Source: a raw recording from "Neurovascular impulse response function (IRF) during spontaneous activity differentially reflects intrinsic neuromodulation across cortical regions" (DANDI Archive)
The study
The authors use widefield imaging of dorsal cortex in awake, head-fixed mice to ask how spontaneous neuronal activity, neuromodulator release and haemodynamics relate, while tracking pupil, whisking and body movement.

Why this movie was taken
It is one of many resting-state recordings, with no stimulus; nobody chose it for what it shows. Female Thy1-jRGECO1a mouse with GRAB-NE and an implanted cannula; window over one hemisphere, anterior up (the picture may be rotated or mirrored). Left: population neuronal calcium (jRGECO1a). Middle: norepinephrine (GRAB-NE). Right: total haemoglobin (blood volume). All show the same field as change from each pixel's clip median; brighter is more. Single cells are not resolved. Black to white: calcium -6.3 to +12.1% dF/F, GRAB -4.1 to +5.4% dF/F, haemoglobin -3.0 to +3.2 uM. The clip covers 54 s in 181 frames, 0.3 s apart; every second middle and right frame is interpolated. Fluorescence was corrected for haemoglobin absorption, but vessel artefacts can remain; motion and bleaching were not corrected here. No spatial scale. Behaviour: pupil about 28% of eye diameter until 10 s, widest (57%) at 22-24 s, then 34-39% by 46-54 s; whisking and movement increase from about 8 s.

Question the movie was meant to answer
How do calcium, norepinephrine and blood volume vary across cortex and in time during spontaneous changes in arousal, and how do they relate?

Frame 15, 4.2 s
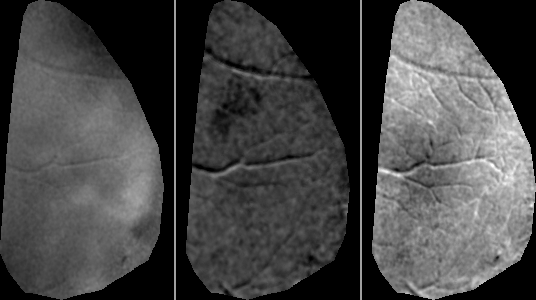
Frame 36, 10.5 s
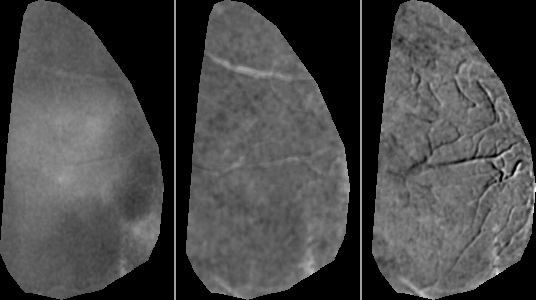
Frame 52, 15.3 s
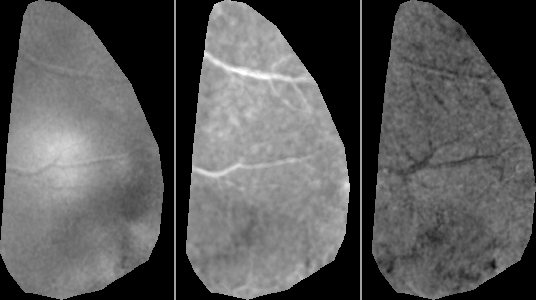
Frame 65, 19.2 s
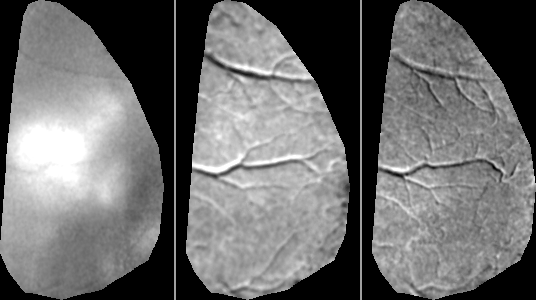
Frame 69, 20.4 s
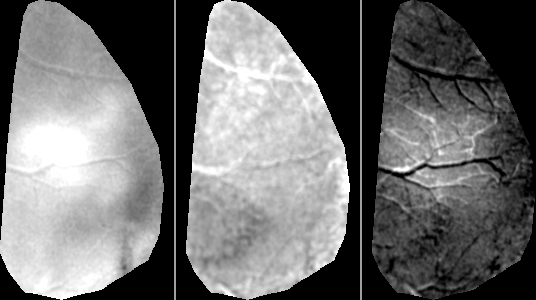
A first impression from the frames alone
A small posterolateral territory appears to change sign with arousal, opposite to its neighbour. Seen: in low arousal one compact spot is repeatedly among the quietest places in cortex, at nearly the same site each time (1.5, 3.0, 4.2, 6.0, 33.9, 35.4, 36.9, 38.4, 40.2, 41.4, 43.2, 46.2, 47.7, 54.0 s). Cortex just in front of it or medial to it often fires at those moments (3.0, 35.4, 36.9, 40.2, 41.4, 54.0 s). During the aroused period almost the same site is a local bright focus while the neighbouring lateral band is below its surroundings (10.5, 13.8, 18.3, 26.4, 30.6 s; also 50.7 s around the late movement). The notes mention single foci and pockets but not this recurrence or reversal. Inference: two adjacent areas, perhaps whisker somatosensory cortex and an auditory or lateral visual area, may compete, with arousal deciding which one is released. The window margin nearby is optically unstable, so the exact contrast could be partly artefact.

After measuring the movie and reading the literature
Probable auditory patch lights up with whisking
In five short recordings from three mice, a small patch at the back and side of the cortex, probably auditory cortex, was dimmer than its neighbour when the mouse whisked little and brighter when it whisked a lot; both patches still tended to rise with whisking, so this is a difference in strength rather than a true reversal.

First, what failed or could not be run. In this clip the patch's relation to pupil does not beat time-shifted controls (p=0.70, 0.38). General competition between the two areas is not supported: once the rest of cortex is removed they correlate negatively only in mouse Thy1_306, and positively in both other mice (+0.30, +0.61, +0.48). No sensory map, raw reflectance or raw fluorescence was available, so the area and the cause are untested.

The first reader's spot itself is real. It is darker than its ring in 14 of 14 cited quiet frames and brighter in 6 of 6 cited aroused frames, at one fixed place. Its contrast follows whisking (r=0.85) and movement (0.62).

It repeats in 5 of 5 calcium clips from 3 mice, counted as 6 hemisphere views. Whisking correlations are 0.56-0.90, each above all 24 shifts, and the main clip's coordinates work unchanged in Thy1_307 (0.77). Spot minus neighbour changes from negative at low whisking to positive at high whisking in 6 of 6 views; the neighbour's own contrast falls in 6 of 6. Some limits: sites in Thy1_332 were chosen as map peaks, and clip 16137843 does not pass the whole-map threshold.

It is a swap of rank, not of sign. In unsubtracted calcium the neighbour never falls with whisking (r=0.10 to 0.74); the patch simply rises more reliably (0.41 to 0.86). Movement explains it better than pupil in most views, but one clip has equal contributions and Thy1_332 confounds them.

Could processing make it? Median subtraction fixes where zero lies and local subtraction exaggerates opposition, but neither makes two neighbours covary differently with whisking. Interpolation affects only GRAB and haemoglobin. Clips are 54 s taken from 10-min runs, so the correlations may be inflated by the excerpt chosen. Edge motion contributes: one vessel component correlates at 0.44 here, yet whisking stays at 0.42-0.77 after removing six. A small GRAB copy is unexplained, and removing it with haemoglobin leaves only 0.22 in one clip. Bilateral agreement (0.95) argues for a neural source.

By position the patch is probably dorsal auditory cortex beside barrel and lateral visual cortex (inference). The nearest paper, PMC5883328, already shows arousal and running raising auditory cortex while lowering barrel cortex and LM; PMC11136495 shows the same spatial order in calcium. The source abstract does not mention it. What remains is a clear new instance of known area-dependent movement modulation.

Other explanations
1. Two areas compete, arousal choosing the winner: about 8%. Tests: correlation of spot and neighbour after removing the rest of cortex is -0.10, -0.26, -0.31 in mouse Thy1_306 but +0.30 (fixed site), +0.61 and +0.48 in the other two mice: negative in 3 of 6 views, all one mouse. Unsubtracted correlation positive in 6 of 6 (0.41 to 0.86). At low-whisk neighbour transients the spot fell in 7 of 12 (this clip), 9 of 9 and 8 of 9; the global mean also fell in the last two, so these are not clean. No perturbation exists.

2. Edge, motion or haemoglobin artefact as the main cause: about 7%. Tests: whisking r after removing six vessel components is 0.77, 0.55, 0.42, 0.67, 0.67, 0.62 (6 of 6 positive). After removing same-site GRAB and haemoglobin contrast: 0.64, 0.56, 0.22, 0.63, 0.88, 0.80, so one clip is largely lost. Against my reading: one vessel component correlates with contrast at 0.44 here; GRAB carries a small copy (slope 4-8%; r=0.61 here, up to 0.73 in Thy1_332), which may be crosstalk, motion or real NE. Raw reflectance and raw jRGECO1a, which the first reader asked for, were not available.

3. Another area (lateral visual or temporal association): about 20% on identity alone, compatible with the movement account.

4. Median subtraction sets where zero lies; it cannot make the spot and neighbour covary differently with whisking.

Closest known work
Nearest: PMC5883328 (opened): widefield voltage imaging; running, and similarly pupil dilation, depolarise auditory and limb cortex and hyperpolarise barrel cortex and LM. Same: adjacent areas with opposite modulation, without stimuli. Different: voltage, running, functionally mapped areas, auditory effect turns negative in long bouts.

PMC11136495 (opened): mesoscope calcium; in an example side-mount session neurons most correlated with walking, pupil and whisking concentrate in M1, limb and dorsal auditory areas, least in barrel, nose and mouth areas. Different: single neurons, no focal dip at rest. Its Figure 5 group result also lists AUDpo and TEa on one side as not significant.

PMC13326863 (opened): spontaneous whisking excites some auditory cortex neurons and suppresses others; no neighbouring-area contrast.

PMC10592480 (opened by keywords): strong resting activity in lateral somatosensory and visual cortex; no auditory reversal in passages read.

Left as new: only the description of a compact patch-versus-neighbour swap at population-calcium level with spontaneous whisking, in 3 mice.

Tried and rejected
Pupil as driver in the main clip: failed (shift p=0.70). General competition: came out against (positive rest-removed correlation in 3 of 3 views from other mice). Artefact: vessel, haemoglobin and GRAB regressions weaken but mostly do not remove the relation; one clip falls to 0.22. Not runnable: raw reflectance and raw fluorescence, atlas or sensory maps, full runs, lags below 2 s, and a calcium-insensitive red fluorophore.

